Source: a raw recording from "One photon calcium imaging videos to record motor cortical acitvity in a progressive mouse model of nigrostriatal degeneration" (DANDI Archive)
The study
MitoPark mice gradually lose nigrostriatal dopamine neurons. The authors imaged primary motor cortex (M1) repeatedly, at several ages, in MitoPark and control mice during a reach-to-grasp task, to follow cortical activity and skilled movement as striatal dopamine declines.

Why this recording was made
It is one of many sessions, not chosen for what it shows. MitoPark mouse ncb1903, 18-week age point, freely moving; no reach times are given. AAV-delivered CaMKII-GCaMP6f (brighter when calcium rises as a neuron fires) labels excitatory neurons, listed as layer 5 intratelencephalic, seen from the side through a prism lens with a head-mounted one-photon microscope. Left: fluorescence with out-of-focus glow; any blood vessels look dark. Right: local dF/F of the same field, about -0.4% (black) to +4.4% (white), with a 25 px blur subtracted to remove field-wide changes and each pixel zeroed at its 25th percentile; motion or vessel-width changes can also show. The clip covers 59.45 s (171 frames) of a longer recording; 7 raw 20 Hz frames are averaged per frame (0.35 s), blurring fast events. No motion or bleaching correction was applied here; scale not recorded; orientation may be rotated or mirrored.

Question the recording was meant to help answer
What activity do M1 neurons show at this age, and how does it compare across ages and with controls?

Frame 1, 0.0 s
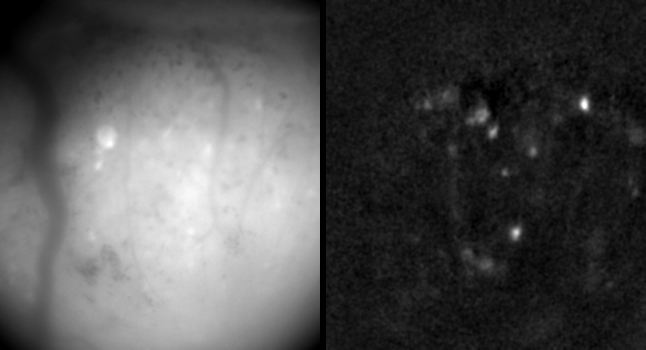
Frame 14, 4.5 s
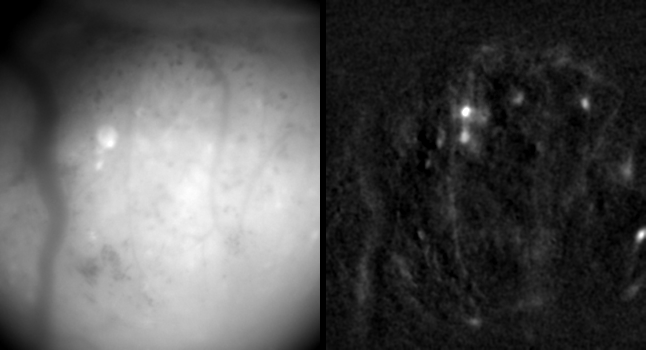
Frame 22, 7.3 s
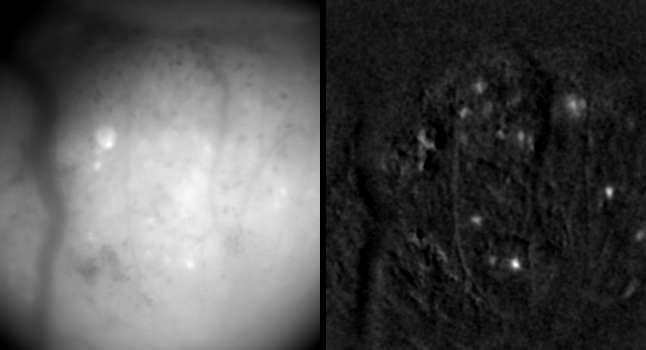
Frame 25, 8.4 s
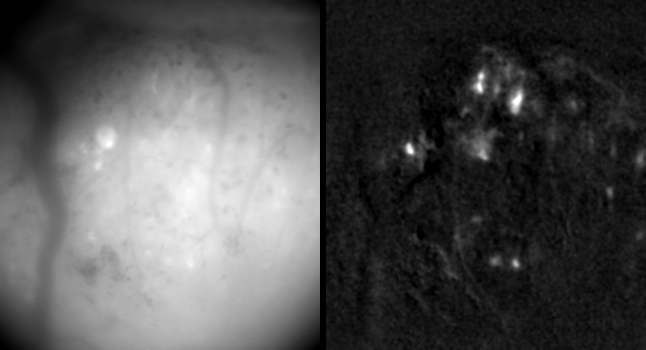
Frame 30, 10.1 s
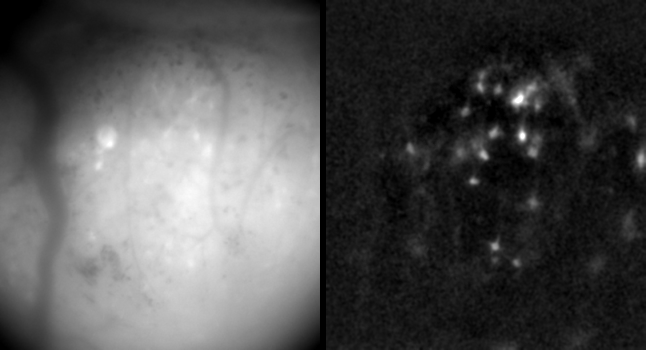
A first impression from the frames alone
The 49 s ensemble looks like a return of cells active in the first 1.4 s. Seen: the upper-right cell and the right-hand neuron that are bright together at 1.4 s lie at the same positions as two of the strongest cells at 49.0 s. The central cell of the 49.0 s set is also weakly lit at 0.0 s. The right-hand neuron is not evident in the other sampled frames until 49.0 s, while the upper-right cell also fires without it at 28.7-32.2 s. The notes described the 49 s group as new recruits. Inference: a small assembly may be reinstated after about 48 s, perhaps with a repeated action or shared input. The match was picked after viewing, and population co-activity was at chance.

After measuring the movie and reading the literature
Two neurons overlap twice; no wider group returns
In one minute of recording from the motor cortex of a Parkinson-model mouse, 2 of the 14 cells active at about 49 s had also been bright together at about 1.5 s, but the other 12 had not passed the same activity threshold then, and the repeat of this hand-picked pair is not clearly more than chance.

Motor cortex cells that share an input or a movement should light up together when it recurs. The first reader proposed that three cells active near 49 s were a small assembly returning from the first 1.4 s.

The test that would decide the cause, alignment to reaches over the full session, cannot be run here.

Two of the three cells do repeat. The upper-right cell (UR) and right-hand neuron (RH) keep their footprints to within 0.2 px, motion stays under half a pixel, and the left panel shows the same events. They peak at frames 6 and 5, then both at 142. The central cell is only fading at the start while RH rises, and has its own events in between. UR also fires without RH at 28-32 s, and RH without UR at 43.4 s.

The wider group mostly does not repeat. Of 14 cells active at 49 s, 2 were active in the first seven frames (0.67 expected, p=0.128). A looser threshold gives 4 of 22 (p=0.038), but the two additional cells were fading from before the clip. Without UR and RH, the similarity of the two patterns falls from 0.42 to 0.01, and from 0.40 to -0.11 on the left panel. Planting one additional returning cell gives 0.18 on average but as little as 0.03, so a single weak member is not firmly excluded.

Is the pair special? Evidence for it: none of 161 shifts reaches its correlation of 0.56, which is 0.52 even without the 49 s event. The overlap of the two epochs is among the top 0.8-5.5% of distant window pairs, depending on threshold. With only large events, a partner at both RH peaks arises in 6% of shifts. Evidence against: it was picked after viewing. 114 of 3,486 pairs pass the same shift test, against 98.7 by chance (p=0.10), and with ordinary thresholds RH finds such a partner in 27-35% of shifts. Pairs with distant joint peaks number 10 against 5.8 (p=0.115). That test is positive in 2 of 5 other movies, one MitoPark and one control, so real recurrence can be detected, and two positives say nothing about genotype.

The excerpt contributes: UR is already active when it starts, and two events per cell are few.

The nearest known result opened is PMC8376248, with recurring ensembles tested against shuffles; the source paper, PMC13252005, measures pairwise synchrony. Nothing new is established.

Seen: two cells overlap twice. Inferred: coincidence plus selection (about 0.65), or shared input to this pair (about 0.27). A returning assembly is not supported.

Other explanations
(a) Shared input or tuning of UR and RH only, about 0.27. For: peaks at frames 6/5 and 142/142; the against list above. Against: each fires without the other (28-32 s, 43.4 s); RH correlates better with two other cells, (291,244) 0.70 and (147,142) 0.61, though both share with it only the 49 s event; selection-aware tests mostly not significant.
(b) Return of three or more cells, about 0.05. For: at the loosest threshold 4 of 22 are shared, p=0.038; RH-central r=0.44 with 0 of 161 shifts. Against: RH-central is -0.12 without the 49 s event; the two additional cells are fading, not rising; without UR and RH, similarity between about 1 s and 49 s is 0.01 on the right panel and -0.11 on the left. Planting 1, 2, 3 or 5 additional cells gives mean 0.18, 0.32, 0.40, 0.54 but minima of 0.03, 0.09, 0.12, 0.23, so one weak additional member is not firmly excluded.
(c) Motion, glow or different cells, about 0.03. Against: shifts under 0.5 px; matched footprints; a left-panel measure gives UR-RH r=0.55 and the same population result.
(d) Repeated or spliced frames: no identical consecutive frames (minimum difference 3.1 grey levels); most active cells differ between epochs.

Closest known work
PMC8376248 (opened, passages): nearest in kind; ensembles in mouse visual cortex layer 2/3 recur over up to 46 days and exceed shuffles; here there is one overlap of two cells in M1 that fails most selection-aware tests. PMC13252005 (opened, passages): same dataset; pairwise synchrony, not recurrence of one set. PMC10601372 (opened, passages): layer 5a IT cells, 123 with stable and 151 with less stable lever-pull activity across sessions; aligned to behaviour. PMC12562322 (opened, passages): M1 imaging in hemiparkinsonian rats; no recurrence test in the passages read. What is left as new: nothing established; only this one pair's overlap.

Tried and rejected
Motion and different cells. Population synchrony: in the main clip maximum onsets in 2.1 s is 14 vs 13.5, p=0.46, with 7-8 at 49 s; maximum co-active cells 13 vs 12.3, p=0.39; above chance in ncb1841 (p=0.024). Controls: a planted 12-cell return gives 0.90, smaller plants; the pair test is positive in 2 other movies.
Could preparation have produced it? Frame averaging (0.35 s) cannot create either event but can make unequal spike times look joint. Excerpting matters: the clip begins during UR's first event, hiding its onset, and two long events in 59 s give weak statistics. Background subtraction and percentile zeroing do not explain it (left panel agrees). Clipping at the display maximum flattens UR peaks (8 frames at 252 or more), so peak frames are approximate. ROIs and thresholds are automatic and unvalidated by hand.

